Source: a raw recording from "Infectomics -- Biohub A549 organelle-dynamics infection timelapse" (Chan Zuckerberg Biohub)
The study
Live A549 human lung adenocarcinoma cells carrying fluorescent reporters are imaged in 3D over time on Mantis, a combined label-free and light-sheet microscope, to follow organelles during flavivirus infection. With this marker the archive holds 45 Zika fields (MOI 5, five wells) and 9 uninfected control fields (one well).

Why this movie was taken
It is one Zika field, well B4, of a systematic collection, not chosen for what it shows. Left: fluorescence, green = SEC61B (endoplasmic reticulum), magenta = pAL17 (viral infection reporter). From general knowledge, not the record, such sensors are anchored in the ER and move into the nucleus when cut by the viral protease. Right: label-free phase of the same field, one plane. 57 frames, 30 min apart, 5 to 33 h after infection (taking the archive's hours post perturbation as the first frame); 0.260 µm per pixel. Nine frames are empty in the archive and shown black. Fluorescence is a projection that may not span the cells' whole depth, shown at gamma 0.7 with fixed contrast; the brightest parts can saturate. Bleaching, drift and focus are uncorrected.

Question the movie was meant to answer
Do the ER marker, the reporter's distribution and cell shape change over these hours in virus-exposed cells, and if so when and in which cells?

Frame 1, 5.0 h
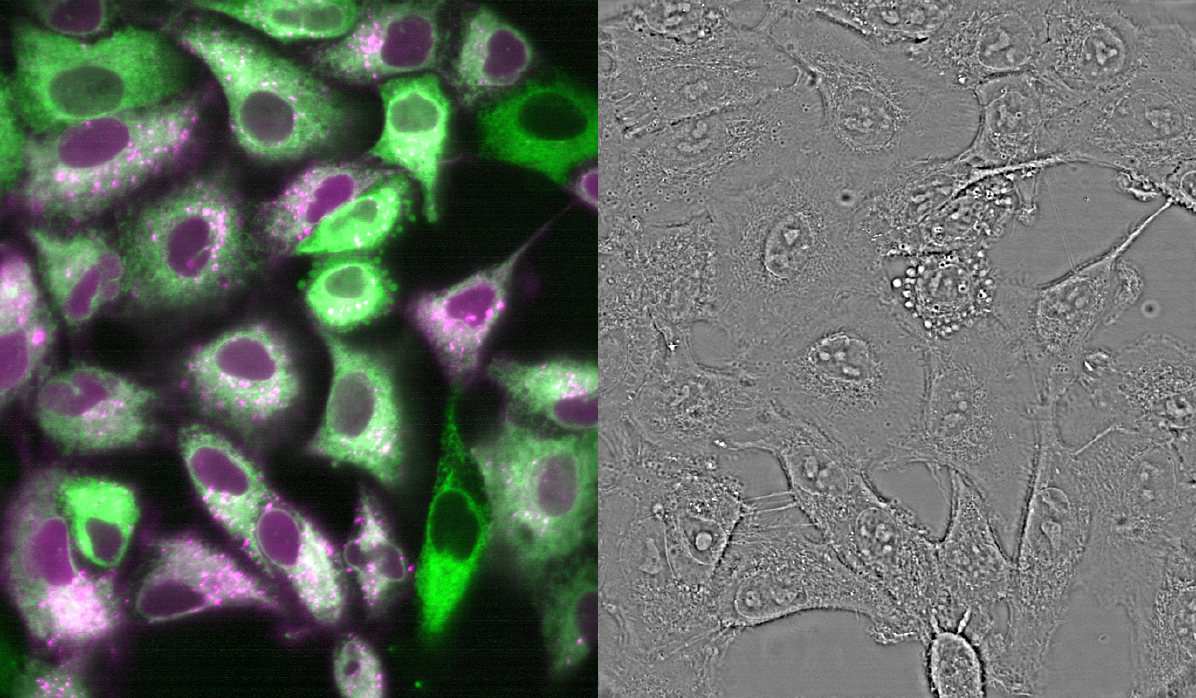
These A549 lung epithelial cells carry two reporters: SEC61B, part of the translocon through which new proteins enter the ER, and pAL17, a sensor of infection. Zika depends on the ER. Its genome is translated there into one polyprotein, which the viral protease NS2B-NS3 helps cut, and in other infected cells the membrane is gathered into replication compartments near the nucleus (PMC10754076). If pAL17 works as such sensors generally do, the protease should free it from the ER to enter the nucleus; with a similar reporter in A549 cells this was first seen at 9.5 h (PMC5850402).

At 5 h most cells are spread and attached, with clear nucleoli in phase and SEC61B filling the cytoplasm around dark nuclei, so the ER looks broadly intact. SEC61B level differs greatly between neighbours, probably from uneven transgene expression. pAL17 overlaps the ER and forms bright perinuclear puncta, perhaps aggregates or lysosomal cargo. Nuclear pAL17 is about half the level of the surrounding cytoplasm, the same as in uninfected cells of the series, so it marks the baseline, probably leakage or out-of-plane signal. A nucleus that rises above its own cytoplasm would be informative. One compact, SEC61B-bright cell near the centre is ringed by blebs, and its elongated neighbour has a few; stress or re-spreading could explain this, and nothing yet ties it to virus.

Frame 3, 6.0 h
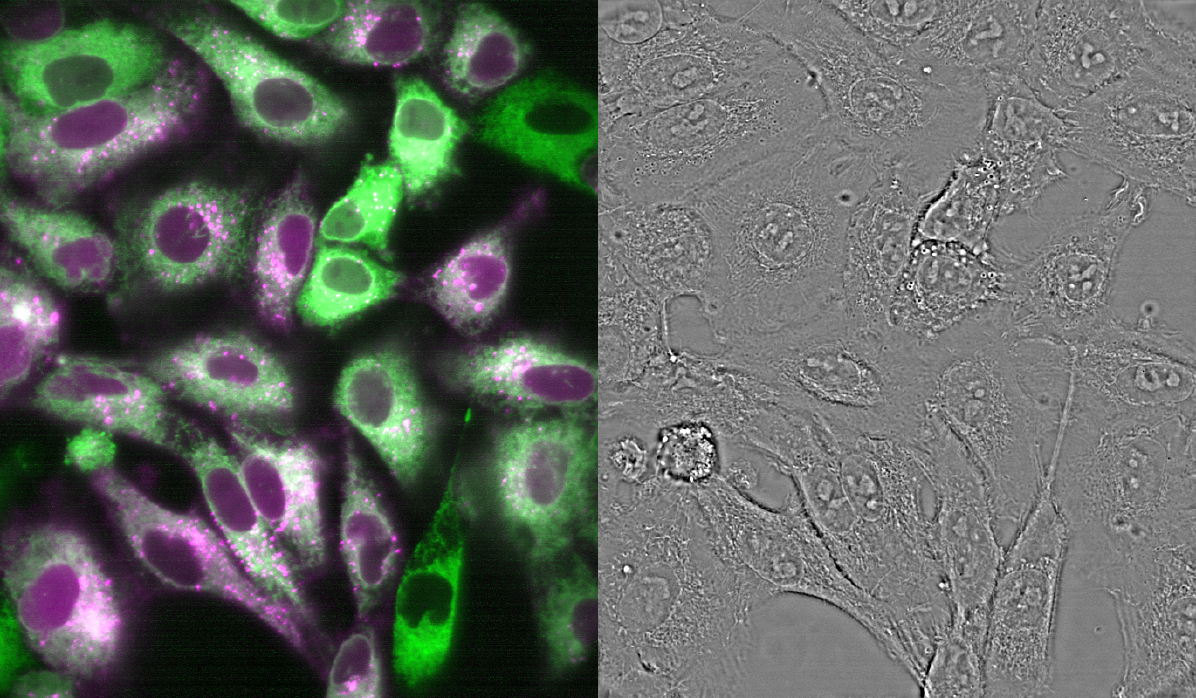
One SEC61B-bright cell at lower left collapses, most likely dying by apoptosis. It is still spread over its neighbour at 5.5 h, but by 6.0 h there is only a small, granular SEC61B-rich ball with no visible nucleus, and a second phase-dense body beside it, perhaps another fragment. pAL17 was weak in its nucleus beforehand, so nothing links this death to viral protease; toxicity from high SEC61B expression is one alternative.

The blebbing cell near the centre goes the other way: it loses most of its blebs and spreads into an angular shape. Blebbing that resolves fits re-spreading, for example after division, at least as well as stress. Its SEC61B-bright neighbour stays compact.

The other cells keep migrating: one right of centre retracts its long process by 5.5 h, and two lower cells slide alongside each other. Their ER still surrounds the nucleus, and nuclear pAL17 stays near half the cytoplasmic level, so there is no sign yet of infection-driven cleavage.

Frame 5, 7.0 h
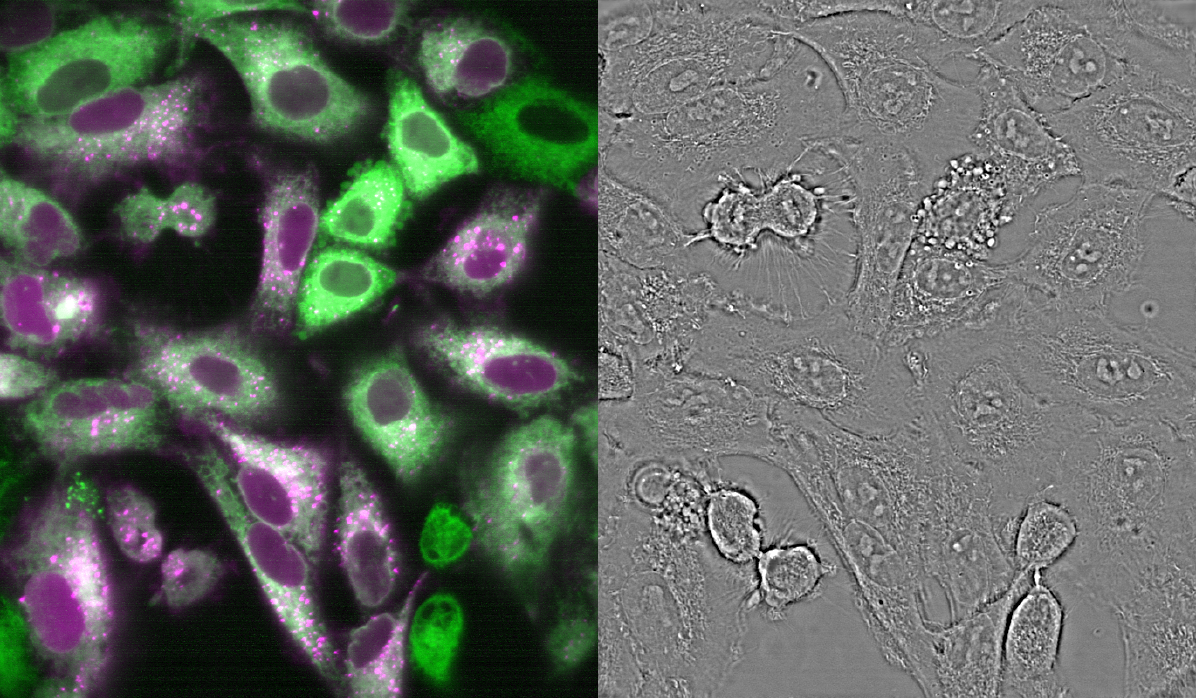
Three cells complete chromosome segregation and begin to separate, so the rounding here is mitosis rather than viral damage. The cell beside the dying one and the SEC61B-bright spindle cell at lower right round up by 6.5 h, with clear nuclear outlines replaced by irregular SEC61B-poor zones, probably condensed chromosomes. By 7.0 h each is a pair joined by a narrow bridge. The third, in the upper left, is still flat at 6.5 h but is a cleaving dumbbell half an hour later, tethered by retraction fibres.

As the nuclear envelope opens, nuclear pAL17 can mix with the cytoplasm, so its loss in these cells does not report protease activity. In the upper dumbbell, most bright pAL17 puncta sit in one daughter.

The dead cell's SEC61B breaks into scattered grains. The middle SEC61B-bright cell now blebs heavily but keeps a distinct nucleus, so its fate is open. Non-dividing cells show no clear nuclear pAL17 rise.

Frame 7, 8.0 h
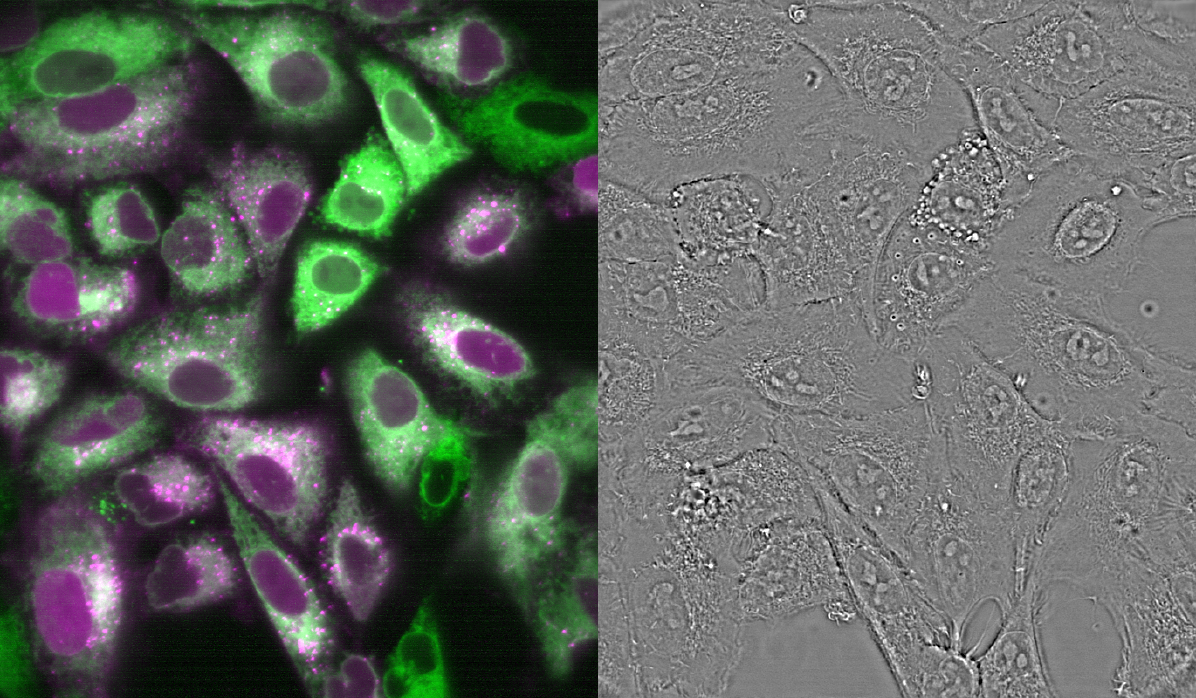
All three dividing cells finish mitosis as viable-looking daughter pairs. By 7.5 h the rounded daughters are flattening as their adhesions presumably re-form, and by 8.0 h they are spread, with SEC61B tracing nuclear rims as the ER-derived envelope encloses the chromosomes. Several daughter nuclei are lobed or notched, notably in the lower-left pair, which fits recent reassembly and also occurs in uninfected cells of this line.

In the upper pair, pAL17 is visible in both nuclei again by 7.5 h and settles at about half the cytoplasmic level. Division alone therefore returns the reporter to its baseline distribution. The daughter that received most pAL17 puncta still has them. The lower-right daughters' nuclei stay dark, consistent with little reporter expression.

One undivided cell behaves differently. In the small cell at the left edge, nuclear pAL17 draws level with its cytoplasm around 7.5 h and exceeds it by 8.0 h, beside a compact SEC61B mass. This is the first plausible sign of viral cleavage.

The blebbing SEC61B-bright cell has smaller blebs and an intact, indented nucleus, so it is persisting rather than collapsing. One cell to its right contracts around a sharply outlined nucleus, with nucleoli still visible; early mitotic rounding or simple retraction could explain this.

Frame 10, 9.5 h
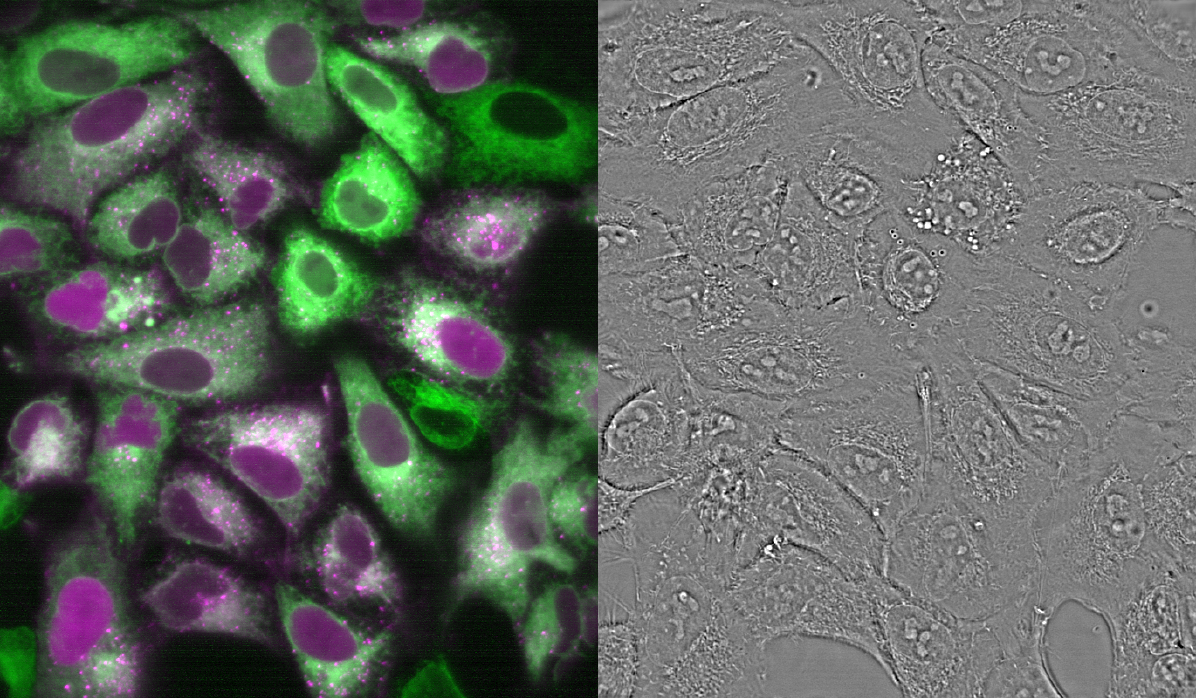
Viral cleavage of pAL17 is now probable in several cells. The small left-hand cell holds about half again as much pAL17 in its nucleus as in its cytoplasm. The large lower-left cell crosses the same line, from about two-thirds of the cytoplasmic level at 8.0 h to well above it at 9.5 h. A cell below the compact SEC61B-bright pair and one near the upper right draw level. The nuclear signal itself rises while the cytoplasm dims, as expected when an ER-held reporter is cut and imported. No nucleus measured in the uninfected fields does this at 9.5 h. Most other nuclei remain near baseline.

ER changes accompany it. In the left-hand cell the compact SEC61B mass loosens into rounded bodies and ring-like shapes, and the nucleus becomes more deeply notched. In the lower-left cell a dense SEC61B patch shifts around the nucleus. Zika gathers ER membrane this way, though overexpressed SEC61B can also build whorls.

Another cell's nucleus goes from two-lobed to a cluster of lobes, from an unknown cause. The lower-left daughters keep spreading, with pAL17 puncta in their nuclear indentations, probably near the centrosome.

The contracted cell right of centre spreads again without dividing, so retraction, not mitosis, explains it. The dead cell's SEC61B grains have mostly disappeared, although phase-dense debris remains.

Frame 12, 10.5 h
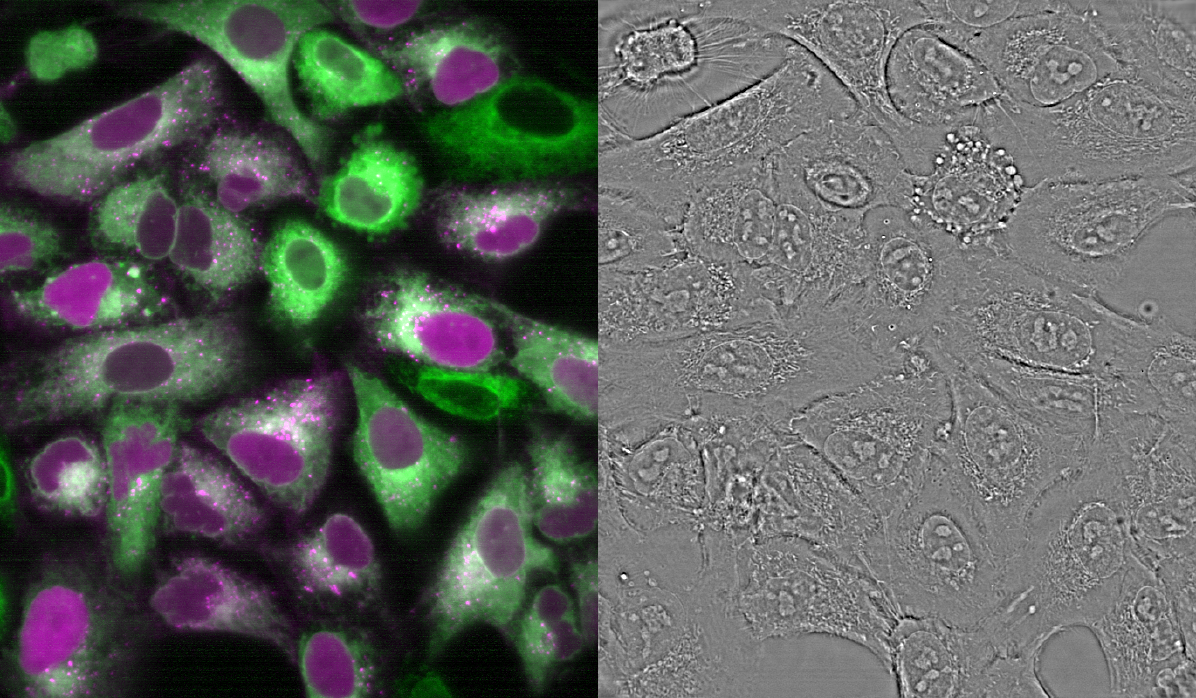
A fourth cell enters mitosis. The flat, SEC61B-rich cell at upper left has a blurred nucleus by 10.0 h, with its nucleoli harder to see, probably as its chromosomes condense and its envelope opens. By 10.5 h it is a compact body held by radiating retraction fibres, with no clear nucleus. That order fits mitotic rounding better than death, and division would confirm it.

The nuclear shift of pAL17 spreads cell by cell. The cell below the compact SEC61B-bright pair and the one near the upper right now join the left-hand and lower-left cells in having nuclei brighter than their cytoplasm. A large lower-centre cell is still cytoplasmic but rising. Other nuclei, including those of the upper-left daughters from 7 h, stay near half the cytoplasmic level.

The left-hand cell keeps its nuclear pAL17 while its ring-like SEC61B bodies give way to a smoother juxtanuclear mass with a few round bodies and its nuclear notches largely smooth out. ER shape thus fluctuates while the reporter's position holds, which makes the reporter the steadier guide.

The blebbing SEC61B-bright cell renews its fringe of blebs yet keeps its nucleus. In the cell to its right, pAL17 fills a lobed nucleus more clearly, beside a denser SEC61B patch, but puncta and overlap in projection make its ratio uncertain.

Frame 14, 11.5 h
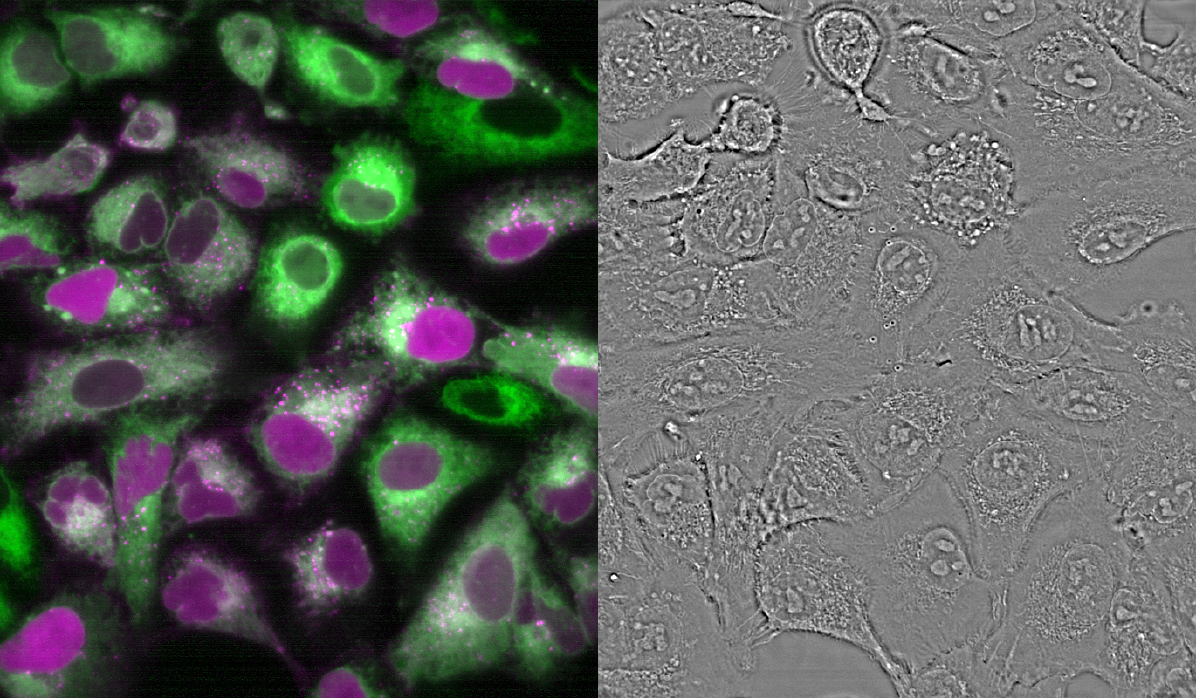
The fourth division is confirmed, and a fifth cell divides just below it. The rounded upper-left cell is already a spreading pair with clear nuclei by 11.0 h. Its elongated neighbour, with a smooth pAL17-positive nucleus at 10.5 h, has only ragged dark patches there by 11.0 h, probably condensed chromosomes, while its cytoplasm gains pAL17. Envelope breakdown would release the nuclear pool this way, so much of that pAL17 was probably soluble rather than chromatin-bound. By 11.5 h it is two daughters, one compact and one spread, each rebuilding a nucleus with little pAL17 enrichment so far.

The large cell at the top edge then contracts within half an hour to a tethered teardrop without a clear nucleus, probably entering mitosis. Continued division argues against widespread cytopathic arrest.

The shift of pAL17 deepens in cells that have begun it. The left-hand cell's nucleus is now about twice as bright as its cytoplasm, beside persistent round SEC61B bodies, and the lower-centre cell has nearly drawn level. The cell right of the blebbing one has a smoother nucleus, also about level with its cytoplasm, and a less dense SEC61B patch, so ER gathering and nuclear entry need not advance in step.

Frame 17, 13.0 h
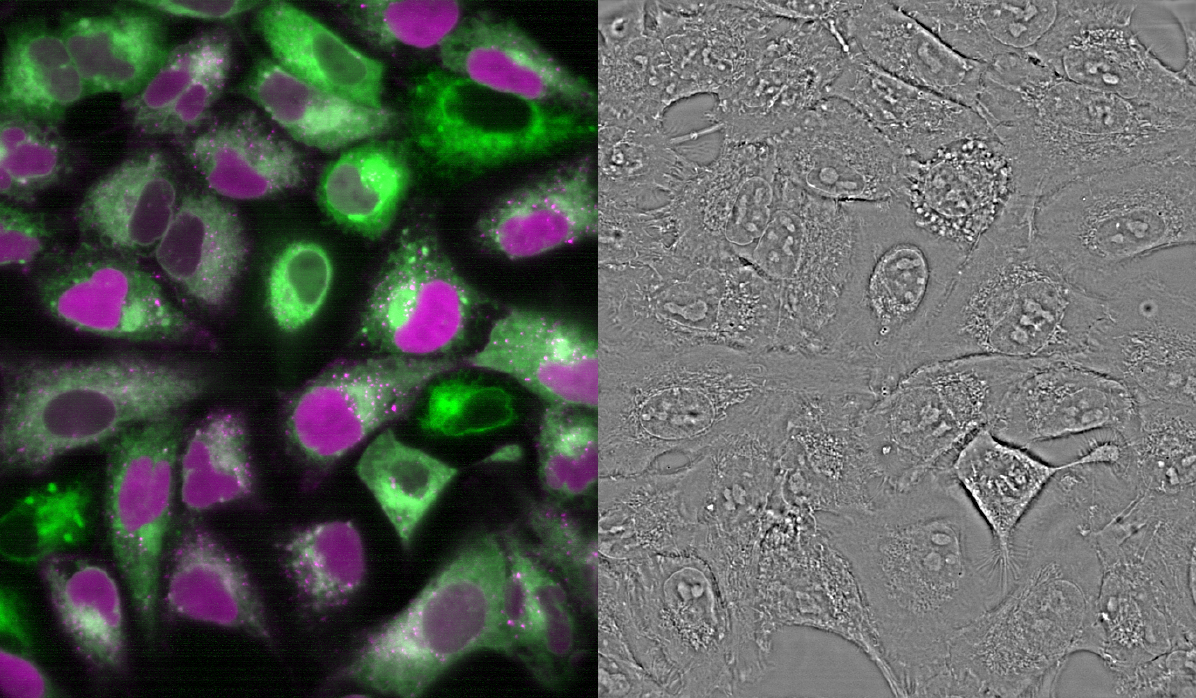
Nuclear pAL17 now exceeds the cytoplasm in nearly half the nuclei that can be measured, against none in the uninfected fields, so viral cleavage is probably spreading through the population. In the lower-centre cell the nucleus has more than doubled its share since 9.5 h as the cytoplasm dimmed. The former upper-left daughters and a broad left-hand cell stay at the uninfected level, so infection looks asynchronous.

In the large cell below the two compact SEC61B-bright cells, SEC61B draws into a dense, smooth mass beside a pAL17-rich nucleus, and by 13.0 h the nucleus curves around it. Zika replication can gather ER this way, although curved nuclei also occur in uninfected cells. The blebbing cell forms a similar mass; its pAL17 is dim, but its nucleus too now exceeds its cytoplasm. In the SEC61B-bright cell at lower right, SEC61B also moves into a juxtanuclear clump, but pAL17 expression there is too low to report protease.

The tethered top cell divides: two bodies at 12.0 h spread by 12.5 h. The fifth division's daughters re-concentrate pAL17 to about their cytoplasmic level, above what division alone restores. A lower-centre cell contracts abruptly by 13.0 h, its nuclear pAL17 fading, probably entering mitosis.

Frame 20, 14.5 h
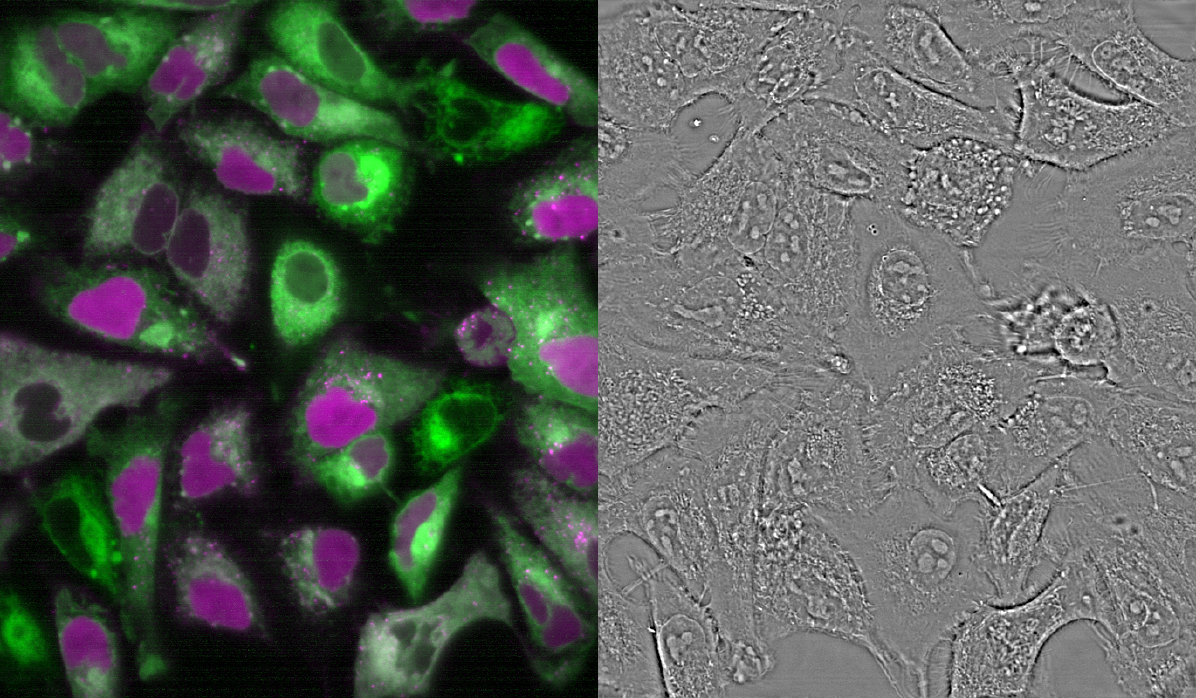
The cell with the clearest ER mass suddenly loses its nuclear barrier and then contracts. Through 13.5 h its nucleus, about twice as pAL17-rich as its cytoplasm, stays curved around the dense SEC61B mass. By 14.0 h pAL17 floods the still-spread cytoplasm, leaving an irregular dark nuclear area. By 14.5 h a small round body remains, with the SEC61B mass gone and ragged protrusions in phase. Envelope breakdown and mitotic rounding would give this order; death is not excluded. Either way, the flood shows that much of the nuclear pAL17 was soluble, as a cleaved reporter should be.

The contracted lower-centre cell did divide. It rounds at 13.5 h, and at 14.0 h is two daughters, still linked by a thin bridge at 14.5 h. In the daughter beside the lower-centre pAL17-rich cell, nuclear pAL17 already exceeds the cytoplasm. Three more cells, at left, lower right and upper right, have ragged nuclear areas by 14.5 h, probably early mitosis, so the virus-exposed population is still cycling.

Most measurable nuclei now hold more pAL17 than their cytoplasm: about threefold in the left-hand cell and twofold in the lower-centre one. The upper-left daughters from 7 h still hold about half. Uninfected cells stay at that lower level, so this is a real shift rather than bleaching.

